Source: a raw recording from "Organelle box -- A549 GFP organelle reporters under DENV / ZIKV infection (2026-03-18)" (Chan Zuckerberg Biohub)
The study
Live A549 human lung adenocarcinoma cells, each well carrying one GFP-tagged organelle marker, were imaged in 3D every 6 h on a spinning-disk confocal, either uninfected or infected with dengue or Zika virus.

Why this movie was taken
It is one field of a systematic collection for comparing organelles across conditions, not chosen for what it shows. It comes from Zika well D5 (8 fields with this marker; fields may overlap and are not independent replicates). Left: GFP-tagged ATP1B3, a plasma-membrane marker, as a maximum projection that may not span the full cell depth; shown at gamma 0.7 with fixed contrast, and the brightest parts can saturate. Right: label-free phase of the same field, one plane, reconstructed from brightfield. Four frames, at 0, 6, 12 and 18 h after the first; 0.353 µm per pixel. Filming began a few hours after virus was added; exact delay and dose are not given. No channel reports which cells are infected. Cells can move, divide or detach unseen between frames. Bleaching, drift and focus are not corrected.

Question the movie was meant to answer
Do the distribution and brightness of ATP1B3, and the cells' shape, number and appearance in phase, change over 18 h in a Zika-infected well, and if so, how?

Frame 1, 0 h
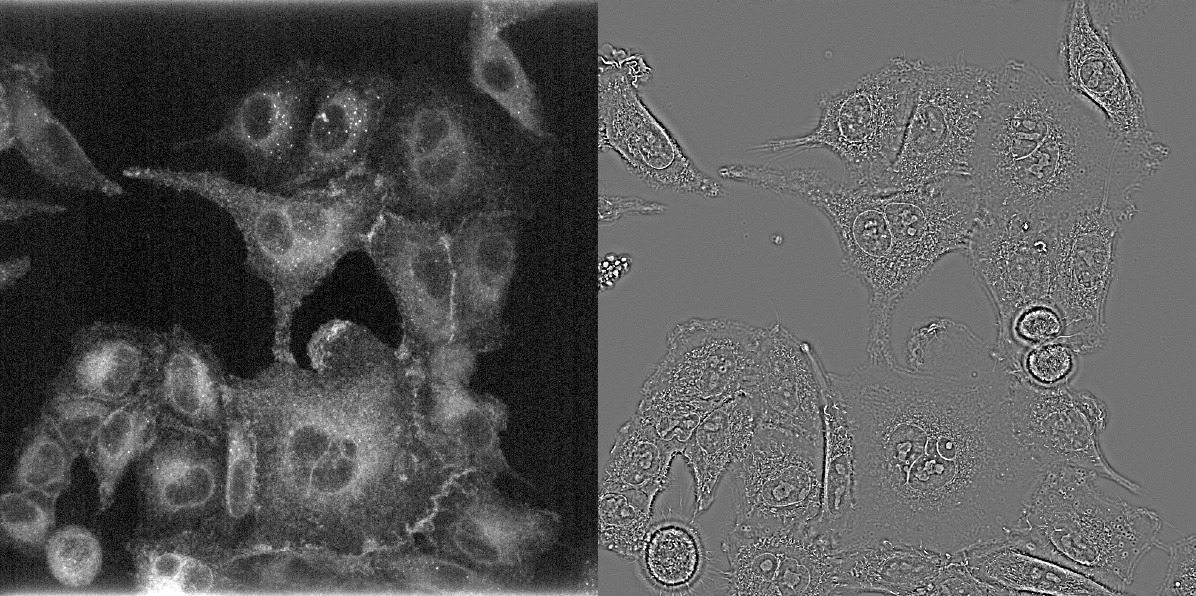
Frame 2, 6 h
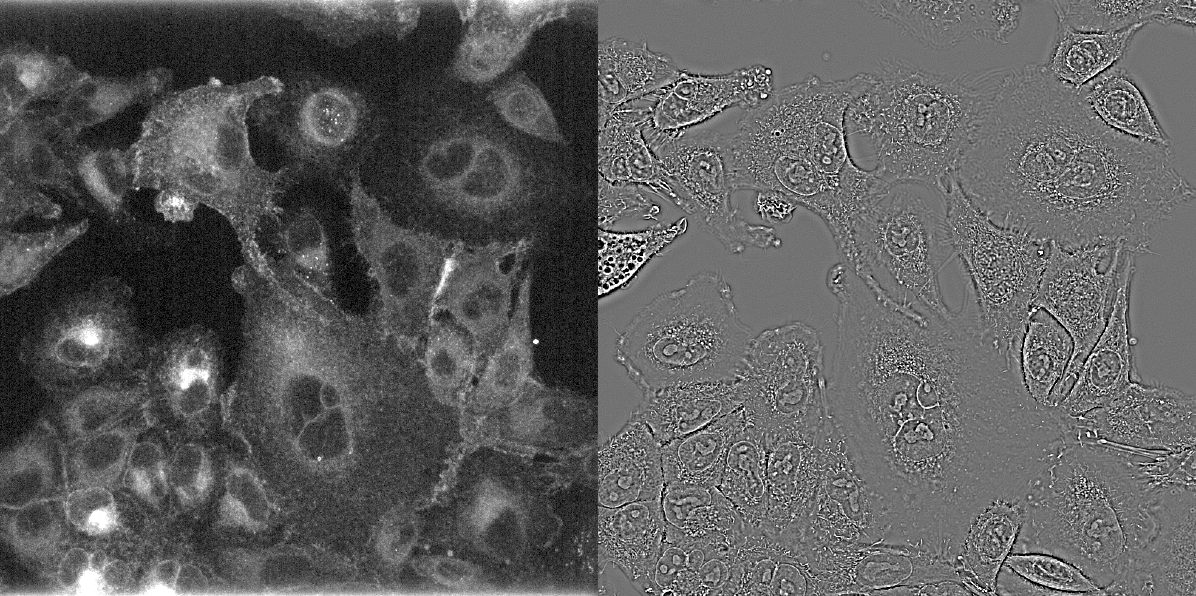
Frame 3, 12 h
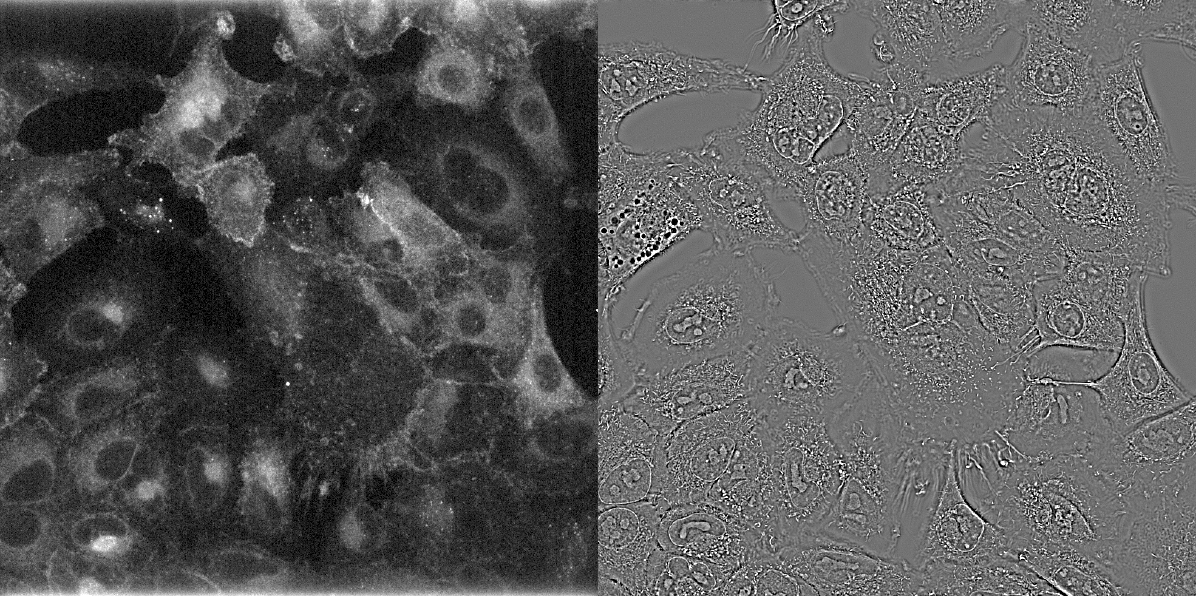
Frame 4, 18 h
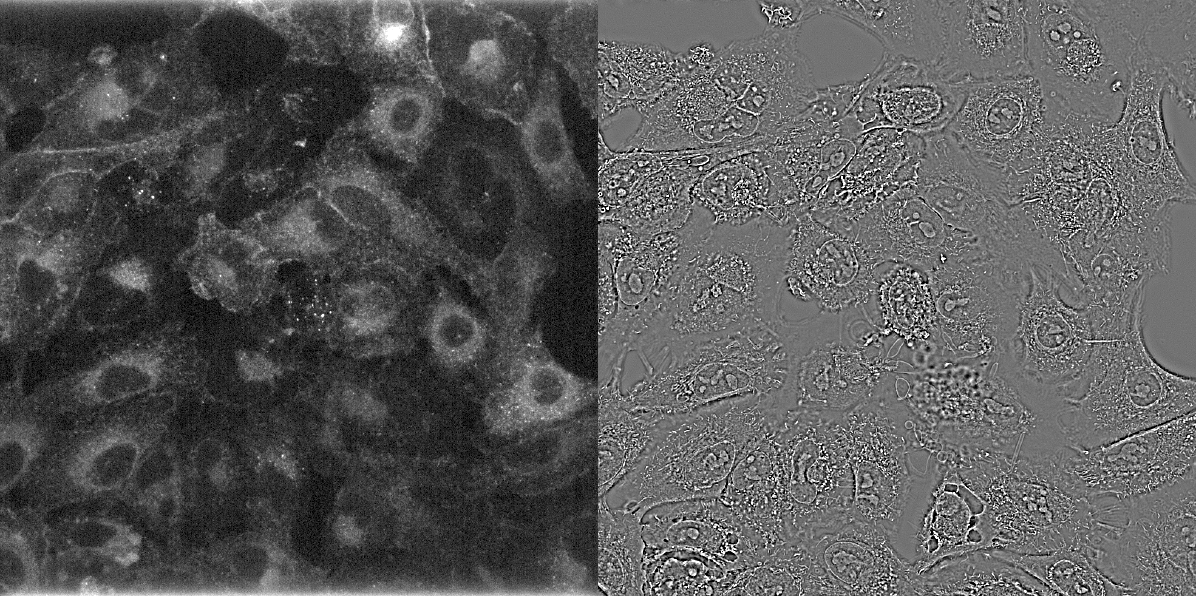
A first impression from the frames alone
ATP1B3 per covered area falls after 6 h in the Zika well, while uninfected wells hold or gain signal. Seen and measured in the notes: signal per covered area is steady to 6 h, about a fifth lower by 12 h, and a quarter to a third below its starting level at 18 h. Most cells stay attached. Other Zika-well fields fall too and uninfected fields do not, so bleaching is unlikely. Inference: loss of a long-lived surface pump faster than its replacement, through host translation suppression, ER retention with degradation, or internalisation. Flattening, focus and well-to-well differences remain open. Less Na+/K+ pump would make cells prone to swelling and vacuolation.

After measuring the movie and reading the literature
Sodium-pump marker dims in virus wells, not controls
In 3 of 3 fields examined from one Zika and one dengue well, a fluorescent part of the cell's sodium pump fades between 6 and 18 hours of filming, while in 3 of 3 fields from two uninfected wells the overall signal rises; that virus is the cause is likely but untested.

ATP1B3 is a beta subunit of the sodium pump, made in the ER and delivered to the surface (established). First, what is missing: no infection stain, no replicate infected wells and no full-depth signal per cell, so cause and mechanism are untested. Independent evidence is two infected wells against two uninfected.

The first reader's observation holds. With display gamma undone and edge bands cut, ZIKV_7's median signal in covered area goes 33.9, 35.3, 23.7, 23.4 over 0, 6, 12, 18 h. Two corrections. The field total at 18 h equals its start (ratio 0.97), because coverage grows from 73% to 98%; the fall from 0 h is largely dilution. From 6 h, at nearly constant coverage, the total drops to 0.74, which is loss. And dengue does it too: totals fall from 6 to 18 h in 3 of 3 infected fields (0.74, 0.70, 0.79) and rise in 3 of 3 uninfected (1.22, 1.27, 1.17, the last compatible with no change). Onset is by 12 h in ZIKV_7 but after 12 h in dengue. Two controls dim slightly per area late on, less than infected fields.

Bleaching common to the plate would dim controls. Defocus would lower fine contrast, which holds or rises in infected fields, and a simulated blur shows that the test works. Projection depth is different: if flattening or a focus offset moved membrane out of the projected slab, the maximum projection could lose signal, and the movies cannot exclude it. A maximum also under-reports stacked membrane.

One binucleate Zika-well cell dims by half in place; another cell stays bright. In late infected frames many cells have a dark periphery and a compact body beside the nucleus. Peak-to-surround ratio ends higher in 3 of 3 infected fields and lower in 3 of 3 controls, but not steadily, and mainly because the surround dims. Blob counts do not rise: this is residue, not shown accumulation.

Best account: infection-linked net loss of the reporter, about 60%. Zika cuts A549 protein synthesis 34% at 24 h and dengue represses translation, but another study sees no arrest with Zika, and a one-third cut suffices only if the pump turns over in hours. ER retention, degradation and internalisation stay open. The main rival is a well effect (18%). Swelling through pump loss is untested.

Nearest opened paper is PMC8265652, on bulk synthesis; ten searches found no report of ATP1B3 level in flavivirus-infected cells. What may be new is the decline of this one protein in living cells; it may just be known shutoff. Decisive: full-depth GFP per cell with viral staining, surface and total blots, cycloheximide in mock cells, replicate wells.

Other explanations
1. Well effect unrelated to virus (exposure, projection depth, media, inoculum): 18%. For: one well per virus; depth and exposure unrecorded. Against: starting totals alike (27.7-30.5 infected, 28.3-29.3 uninfected); two wells fall and two rise; a bright cell persists beside dim ones.
2. Exchange of cells, or loss of bright ones by death or detachment: 10%. For: 6 h gaps, cells not counted. Against: one binucleate cell dims in place; a single cell is thin evidence.
3. Dilution by spreading or flattening: 8% as sole cause, but it explains much of the 0-18 h fall per area (ZIKV_7 total ratio 0.97). It does not explain the 6-18 h fall in total, and un1_2 spreads 0.65 to 0.96 without median loss. Flattening out of the projected depth is untested.
4. Bleaching or lamp drift over the plate: 3%. Controls rise.
5. Defocus: 1%. Fine contrast holds or rises in infected fields and falls slightly in controls.
6. Reporter-only effect (promoter, tag) with native pump unchanged: not testable; lies inside the favoured account.

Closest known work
Nearest opened: PMC8265652: ZIKV in A549; protein synthesis down 34, 64, 68% at 24, 48, 72 h. Same cell and virus; bulk synthesis, no pump or surface protein in the passages read. Left as new: live, single-protein decline of a pump subunit, in Zika and dengue wells, with residue near the nucleus.
PMC5225315 (opened): DENV and ZIKV repress host translation; A549 polysomes with DENV. Bulk translation.
PMC10653888 (opened): A549; arrest with DENV4, not ZIKV; conflicts with pure shutoff.
PMC7363852 (opened): pump inhibitors block ZIKV; pump level in infected cells not found in searched passages.
PMC9308787 and PMC11274427 (abstracts only): ouabain against ZIKV; H. pylori lowers membrane Na,K-ATPase.
PMC6213159 (abstract only): secretory machinery in ZIKV, review.

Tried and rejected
Against my reading: ZIKV_7 total at 18 h equals 0 h; un2_7's rise includes no change; un2_7 mean per covered area falls from 12 to 18 h (47.2 to 41.4) and un1_2's slips 47.5 to 45.0 (phase mask), so late dimming per area is not unique to infection, only smaller; control un2_8 binucleate cell ends lower (51.3, 63.4, 64.8, 46.0), though its disc overlaps the frame edge or gaps; DENV_3 shows no fall in total by 12 h.
Counting compact blobs by absolute brightness: no rise in Zika (13, 17, 13, 5) and controls have as many. Top-5% share: no clear separation. Peaks with ratio over 2.5: 16 to 19 in both Zika fields, little change. So clumps are residue amid dimming, not shown accumulation.
Giant-cell track withdrawn; ZIKV_2 bright cell not securely the same at 0 h; control un2_7 track loosely centred.
Phase texture rises in Zika (SD 27 to 38; 25 to 38), barely in DENV_3 (24 to 28). Swelling or vacuolation through pump loss: untestable. Nuclei not counted, so loss per cell unmeasured. Sandbox folders I had not opened were not used.

